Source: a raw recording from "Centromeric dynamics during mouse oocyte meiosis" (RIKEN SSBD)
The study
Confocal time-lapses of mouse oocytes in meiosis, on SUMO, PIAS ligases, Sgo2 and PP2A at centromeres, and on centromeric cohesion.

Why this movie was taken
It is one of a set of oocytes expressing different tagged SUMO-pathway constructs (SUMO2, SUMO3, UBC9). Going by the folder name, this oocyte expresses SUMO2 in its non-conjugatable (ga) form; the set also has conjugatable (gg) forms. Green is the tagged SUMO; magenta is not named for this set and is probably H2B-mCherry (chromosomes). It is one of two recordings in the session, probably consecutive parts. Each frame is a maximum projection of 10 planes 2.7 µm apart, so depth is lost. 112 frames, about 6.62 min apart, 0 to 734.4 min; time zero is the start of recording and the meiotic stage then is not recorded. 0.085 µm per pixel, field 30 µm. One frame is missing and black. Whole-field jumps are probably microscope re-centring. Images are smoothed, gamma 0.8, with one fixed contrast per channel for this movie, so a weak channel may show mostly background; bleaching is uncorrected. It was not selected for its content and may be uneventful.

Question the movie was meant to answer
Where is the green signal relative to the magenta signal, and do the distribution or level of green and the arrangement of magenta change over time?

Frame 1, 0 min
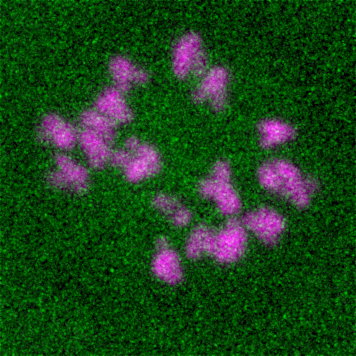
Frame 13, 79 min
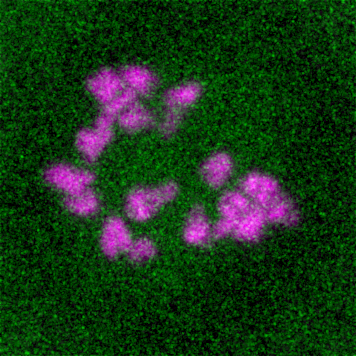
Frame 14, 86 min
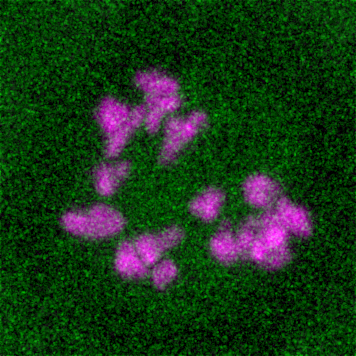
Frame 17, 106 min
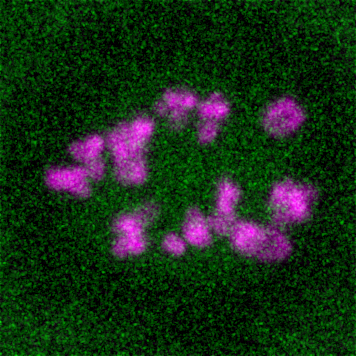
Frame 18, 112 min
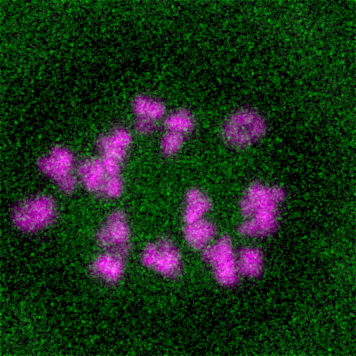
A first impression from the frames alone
Non-conjugatable SUMO2 falls through meiosis I, then rises strongly from anaphase I into metaphase II. The frames show SUMO2 dimming to a low at about 384-404 min, starting to recover before homologues part, and ending in metaphase II at the brightest level of the recording. Uncorrected bleaching cannot produce a rise. Presumed H2B does not rise in parallel and looks no brighter at 734 min than in meiosis I. It is inferred that continued translation of injected RNA, lower turnover after APC/C activation, or movement of the imaged volume toward the cortex could each contribute. Other ga oocytes from this set are reported to brighten around anaphase I, so a stage-linked change is plausible.

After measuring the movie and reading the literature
SUMO2 glow dips, then climbs, without needing division
In four of four mouse eggs carrying a SUMO2 that cannot attach to other proteins, the green signal fades (only slightly in one) and then climbs; the climb starts before the chromosomes separate in all three that divided and also happens in the one that shows no separation, so division is not needed, but the cause was not tested.

Untested first: the cause. There is no inert co-expressed protein, no bleaching control, no block of synthesis or degradation, and no raw depth information, so mechanism is inference throughout.

What is seen is that the first reader's curve is real. In the main oocyte green in bright cytoplasm falls from 57 to 21, lowest near 397 min, then climbs to about 168 by 734 min. The chromosome label stays near 122, 117 and 131, apart from a telophase peak. A late rise appears in 4 of 4 SUMO2ga oocytes. The early fall is clear in three (51-73%) and only 11% in L2. Bleed-through and saturation are excluded. Clipping of dark pixels and maximum projection make fold changes approximate, and a dark zone around the spindle exaggerates the fall there.

Position contributes. When the main field re-centres after anaphase, both channels step up within one interval. But at a fixed 6-10 µm from the in-plane edge green still rises 2.9-fold while magenta slips from 131 to 120; this could be measured only in the main movie.

Anaphase is not required. In 3 of 3 SUMO2ga oocytes that divide, green is already 25% above its minimum 40-73 min before homologues part. In the one oocyte with no visible separation by 734 min, L3, green doubles by 424 min with magenta flat and keeps rising. Against a wider claim, in main and L1 most of the rise comes after anaphase, and tagged UBC9 (one oocyte) rises early, falls back, then climbs steeply through anaphase. An added boost at anaphase is therefore not excluded, and APC/C activity in L3 was not measured.

The ordinary reading, about 60% likely, is that the oocyte keeps making tagged protein, presumably from injected mRNA, until synthesis overtakes bleaching or turnover. The late rise is near-linear in main and L3, but less so in L2, L1 fits an exponential slightly better, and the windows were chosen after seeing the curves. Green in the L1 polar body later falls. The nearest paper opened, PMC11190569, shows injected reporters accumulating before anaphase. PMC7070028 counts against: a polyadenylated mCherry brought to plateau overnight stays flat, so the present oocytes must not have been at plateau. Left as new is only this SUMO2ga curve and its unexplained early fall.

The record has no paper text. The probable source, Ding et al. 2018, cited in PMC9194678, could not be read, so whether it plots these levels is unknown.

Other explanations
1) Anaphase or APC/C needed for the rise (about 5%): against, 3 of 3 early onsets and 1 of 1 rise without separation. Weaker form, anaphase adds a boost to an ongoing rise (about 15%): not excluded; the steepest change in main and UBC9 is around anaphase, where the field also moves. APC/C activity was not measured, so activity without visible separation in L3 is not excluded.
2) Optical depth or position as the main cause (about 10%): certainly contributes. For: one-interval step in both channels (main 78-79); UBC9 green falls from about 55 to 27, then more than doubles around spindle reorientation and anaphase; L3 magenta rises 24% and a cell edge appears in its last frames. Against: 2.9x at fixed in-plane distance in main with magenta falling; in L3 green doubles with magenta flat.
3) Shared laser, detector or display drift (about 3%): against, fixed contrast within each movie, magenta flat, +25% onsets spread over 285-450 min on the same clock.
4) Timed turnover specific to free SUMO2 (about 7%): for, a dip in 4 of 4 SUMO2ga (one only 11%) and none at the start of 1 of 1 UBC9; against, one control of unknown expression level and uncorrected bleaching.
Cause of the fall alone: bleaching, dispersal after nuclear breakdown (SUMO3gg nuclear signal is lost in about 10-20 min in L13, a check, probably too fast), exclusion and turnover were not separated.

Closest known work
Nearest: PMC11190569 (passages opened). Injected Ccnb1 and Mos 3'UTR YFP reporters raise their translation rate from 30 min-1 h after nuclear breakdown, before anaphase. Same: a fluorescent protein from injected mRNA rises before anaphase. Differs: CPE-controlled mRNAs, mCherry ratio, no SUMO, no dip. Left as new: only the SUMO2ga level curve itself and its unexplained early fall.
PMC7070028 (passages opened): YFP reporters accumulate; polyadenylated mCherry, held overnight to plateau, does not change significantly. This counts against continued synthesis unless the present oocytes were not at plateau.
PMC8280194 (passages opened): VFP-securin and cyclin B1 destruction aligned to polar body extrusion; different proteins and direction.
PMC9194678 (passages opened): endogenous SUMO2/3 near MII chromosomes, fixed cells, no time course.
PMC5658433 (passages opened): cyclin B reporters; no matching curve in the passages read.
PMC4616058 (abstract only): SENP3 in mouse oocytes.

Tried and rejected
- Magenta bleed-through: rejected, green 0.0 on bright chromosomes in L2 from frame 97.
- Saturation: at most 0.8% of pixels in main.
- In-plane edge distance as sole cause: rejected in main only.
- Anaphase as a requirement: rejected by 3 of 3 early onsets and 1 of 1 undivided oocyte. Anaphase as an added boost: not rejected.
- Projection or clipping as the source: a maximum projection of noisy planes and a clipped black point can distort fold changes and exaggerate the dip, and the projection hides depth. They are unlikely to create the L3 rise with near-flat magenta, but could account for part of every curve. No averaging over cells was used.
- Chromosome enrichment of SUMO2ga: core/shell ratio mostly 1.0-1.4 but below 1 in main mid-meiosis; not claimed.
- SUMO3gg L13: ends in prometaphase, so no control for the rise; suggests '_2' recordings precede '_1' (inference).
- Not run (call limit reached): onset sensitivity to other thresholds.
- All 10 literature searches used; none returned a SUMO2ga level curve in oocytes.

